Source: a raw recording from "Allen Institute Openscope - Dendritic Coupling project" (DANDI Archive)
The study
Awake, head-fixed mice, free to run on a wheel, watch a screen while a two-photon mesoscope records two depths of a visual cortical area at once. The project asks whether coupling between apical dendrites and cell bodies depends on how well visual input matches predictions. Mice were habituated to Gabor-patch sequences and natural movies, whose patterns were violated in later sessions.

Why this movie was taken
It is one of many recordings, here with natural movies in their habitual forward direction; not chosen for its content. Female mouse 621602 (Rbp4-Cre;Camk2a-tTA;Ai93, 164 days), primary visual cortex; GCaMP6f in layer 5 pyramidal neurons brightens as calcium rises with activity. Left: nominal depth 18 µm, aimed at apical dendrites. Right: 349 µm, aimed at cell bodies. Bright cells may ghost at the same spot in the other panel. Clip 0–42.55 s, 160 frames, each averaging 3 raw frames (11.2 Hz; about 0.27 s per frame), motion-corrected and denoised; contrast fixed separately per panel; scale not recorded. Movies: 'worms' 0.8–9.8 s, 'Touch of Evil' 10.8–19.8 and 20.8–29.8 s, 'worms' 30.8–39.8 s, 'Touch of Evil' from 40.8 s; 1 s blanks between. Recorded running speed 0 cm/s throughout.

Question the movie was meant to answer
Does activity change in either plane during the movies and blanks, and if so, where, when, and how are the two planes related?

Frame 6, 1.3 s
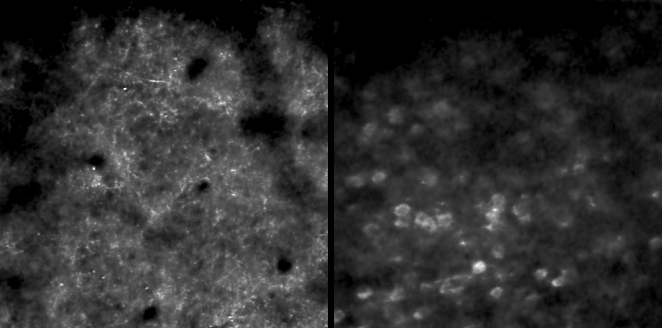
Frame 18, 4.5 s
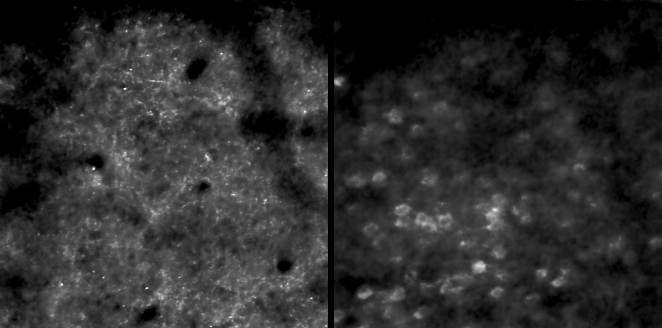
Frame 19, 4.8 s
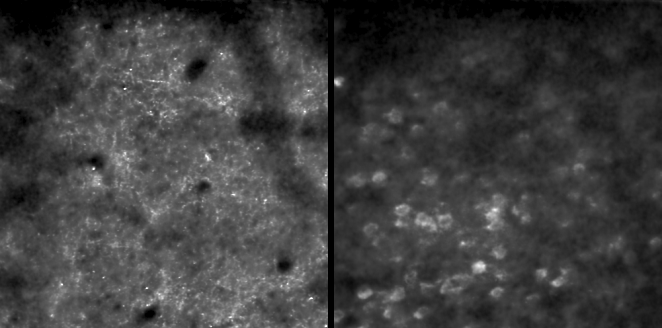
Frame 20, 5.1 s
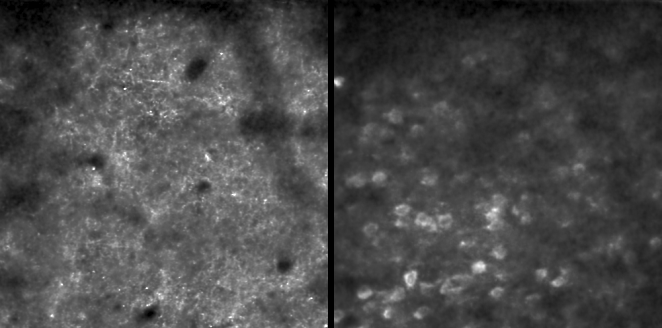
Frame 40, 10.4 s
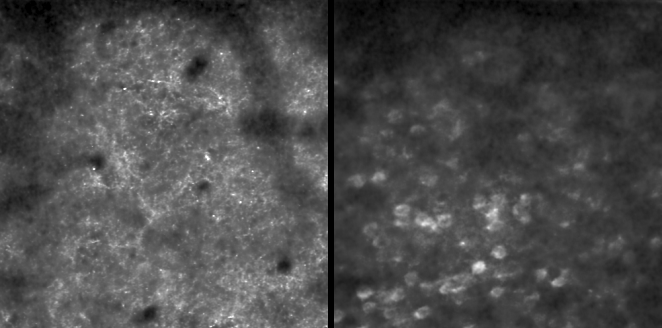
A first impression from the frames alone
Stray light works as an accidental light meter and suggests film order A-B-A-B-B, not the recorded worms-Touch-Touch-worms-Touch. Frames show: in films 1 and 3 the background is low early (1.3-4.5 s; 21.7-24.1 s) and lifts about 4 s after onset (4.8 s; 24.9-25.4 s). In films 2 and 4 it is high early (11.8-13.1 s; 31.6-34.0 s) and falls about 4.2 s after onset (15.0 s; 35.1 s). Film 5 starts like films 2 and 4. The match therefore covers the course within each film, not only the onset. Inference: if this light comes from the monitor, films 1 and 3 were the same clip, and so were 2, 4 and 5. This conflicts with the labels and would turn several puzzling cross-film repeats into ordinary same-film repeats. A stimulus table offset is one possible cause.

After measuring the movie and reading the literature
Leaked screen light exposes mistimed film labels
Stray light that follows the film cycle leaks evenly into both microscope images, and together with the cells' own repeats it indicates that the film labels given for this clip do not fit, most simply because they run about 15 seconds early.

The film files and photodiode record that would settle this were not available. What the pixels show is clear all the same: the background rises and falls in steps that cannot come from neurons. Dim and bright tissue, vessel lumens and both planes shift together (planes r 0.99, slope 0.93), and in 3 of 3 steps all 16 tiles of each panel move alike. The same mouse two days later lacks the signal; a PM clip, probably from the same session, shows it. So 2 of 6 clips carry it, from one mouse. Denoising and averaging blur the edges and clipping hides the lowest values, but neither would make such steps. Jumps recur at fixed phases of the 10 s film cycle in both clips, which points to the monitor as source.

The first reader was right that the light contradicts the recorded order: presentations with the same label differ as much as those with different labels (RMS 33.8 against 31.0). V1 cells partly agree. Recorded 'Touch' films 2 and 3 share no repeated events, nor do the 'worms' films in their first 4 s (cell-body plane, p 0.95 each).

The proposed A-B-A-B-B order is only partly right. Film 1 jumps at 4.8 s whereas film 3 climbs gradually. Cell repeats begin about 5 s before recorded onset, when light is flat: events at 5.8-10.7 s recur 30 s later, beaten by 0 of 137 controls. Boundaries therefore seem misplaced too.

One shift repairs most of this. If listed events occur about 15 s later, same-film light differences fall to 16.4 against 29.3 across both clips. Of the film pairs it predicts, 7 of 14 pair-planes repeat, with 1 of 26 predicted-different ones; recorded labels give 4 of 12 and 3 of 28. Of 40 possible groupings, its grouping ranks first in V1 and second in PM.

Several results go against it. Half the predicted pair-planes fail, including the dark film pair in PM. Both recorded same-film pairs in PM pass in cell bodies. Random labels do as well on light in 14% of cases once offsets are searched, and whole-clip scoring of cells was not significant. The shift was chosen after seeing the data. Among other mice, one clip fits near zero offset and another scores better near -5 s.

The biology is ordinary: cells repeat their responses to repeated films. The nearest paper opened filters stimulus light out of a two-photon rig (PMC7515906). The value here is practical: check these labels against the photodiode, and do not read raw background as activity. The record mentions neither issue, and no source paper was found.

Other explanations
1. The finder's A-B-A-B-B with recorded boundaries. For: films 2, 4 and 5 share light; cell events repeat for 2 of 4 predicted pairs in the cell-body plane (films 2-5, R 0.367; 4-5, R 0.264) and this grouping ranks 8th of 40 in V1 and 2nd in PM. Against: 0 of 4 pairs in the dendrite plane; films 1-3 (R p 0.073) and 2-4 (R p 0.085) do not pass; predicted-different 1-4 and 3-4 do; films 2-4 do not match in the last 5 s (-0.001), and repeats already begin about 5 s before recorded onset. Light at the recorded blanks varies in PM (SD 18.8, against 5.7 at 5.0 s phase); V1 blanks do not favour the shift (2.8 against 4.1-5.2). About 0.15.
2. Labels shifted by two films (+20 s), onset phase kept. For: light RMS 18.2 against 28.8, grouping 2nd of 40 in V1. Against: 3 of 14 pairs; does not explain repeats at 5.8-10.7 s, lag 30 s. About 0.12.
3. Neuropil calcium or arousal. Against: additive, equal in planes 331 um apart, in vessel lumens, film-locked phase. About 0.02.
4. Processing of the excerpt (denoising, 3-frame averaging, fixed contrast, gamma, 8-bit clipping). These can blur edges by a frame or more and hide low values, but would not create reversible uniform steps of 22-43 units at repeated film phases in both planes; clipped pixels were excluded from fits. The listed event times, however, came with the excerpt, and its preparation could itself be the source of an offset. As the cause of the light: about 0.02.
5. Labels right, light unrelated to film. Against: jumps recur at 4.6-5.2 s phase in both clips about 610 s apart, and V1 cell repeats reject recorded Touch 2-3. For: PM recorded pairs pass. About 0.08.

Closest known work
Nearest opened: PMC7515906 (by keyword), a Drosophila two-photon rig with custom filters rejecting bleed-through of stimulus light into the detectors. Same physical problem; it prevents the leak and, in the passage read, does not use it as a clock. What is left as new is only the use of such a leak, with cell repeats, to question the labels of these clips.
PMC10192216 (opened by keyword): predecessor OpenScope soma/dendrite dataset with hardware clock synchronisation; different microscope and stimuli, no stray-light check in the passages read.
PMC8285106 (opened by keyword): Allen Touch of Evil clips were contrast-normalised and greyscale; no leak in those passages.
PMC10335829 (opened by keyword): Allen data-sharing review; timing errors not described in the passages read.
PMC12975128 (opened by keyword): reconstructs movies from V1 activity; related idea, not used to audit labels in the passages read.
PMC8397750 (not opened, abstract): repeated natural movies give sparse reproducible episodes in V1, the basis of the cell-repeat test.

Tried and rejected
Same-film similarity on unfiltered ROI traces after regressing out light: dominated by slow states. Whole-clip label scoring of cell events against random labels: did not reach significance (p 0.24 at +15 s in each clip; recorded labels p 0.31 and 0.22). Grouping by correlation of light profiles at recorded onset: PM film 4 falls with V1 film 3, so no clean two-class order. Offsets of -25 to +12 s leave same-label light about as different as different-label light. Offset -5 s in rec_15984760: better in whole-clip score (p 0.06) but only 1 of 3 pairs passes per plane, no more than the recorded labels. Comparison with film files and photodiode: impossible here.

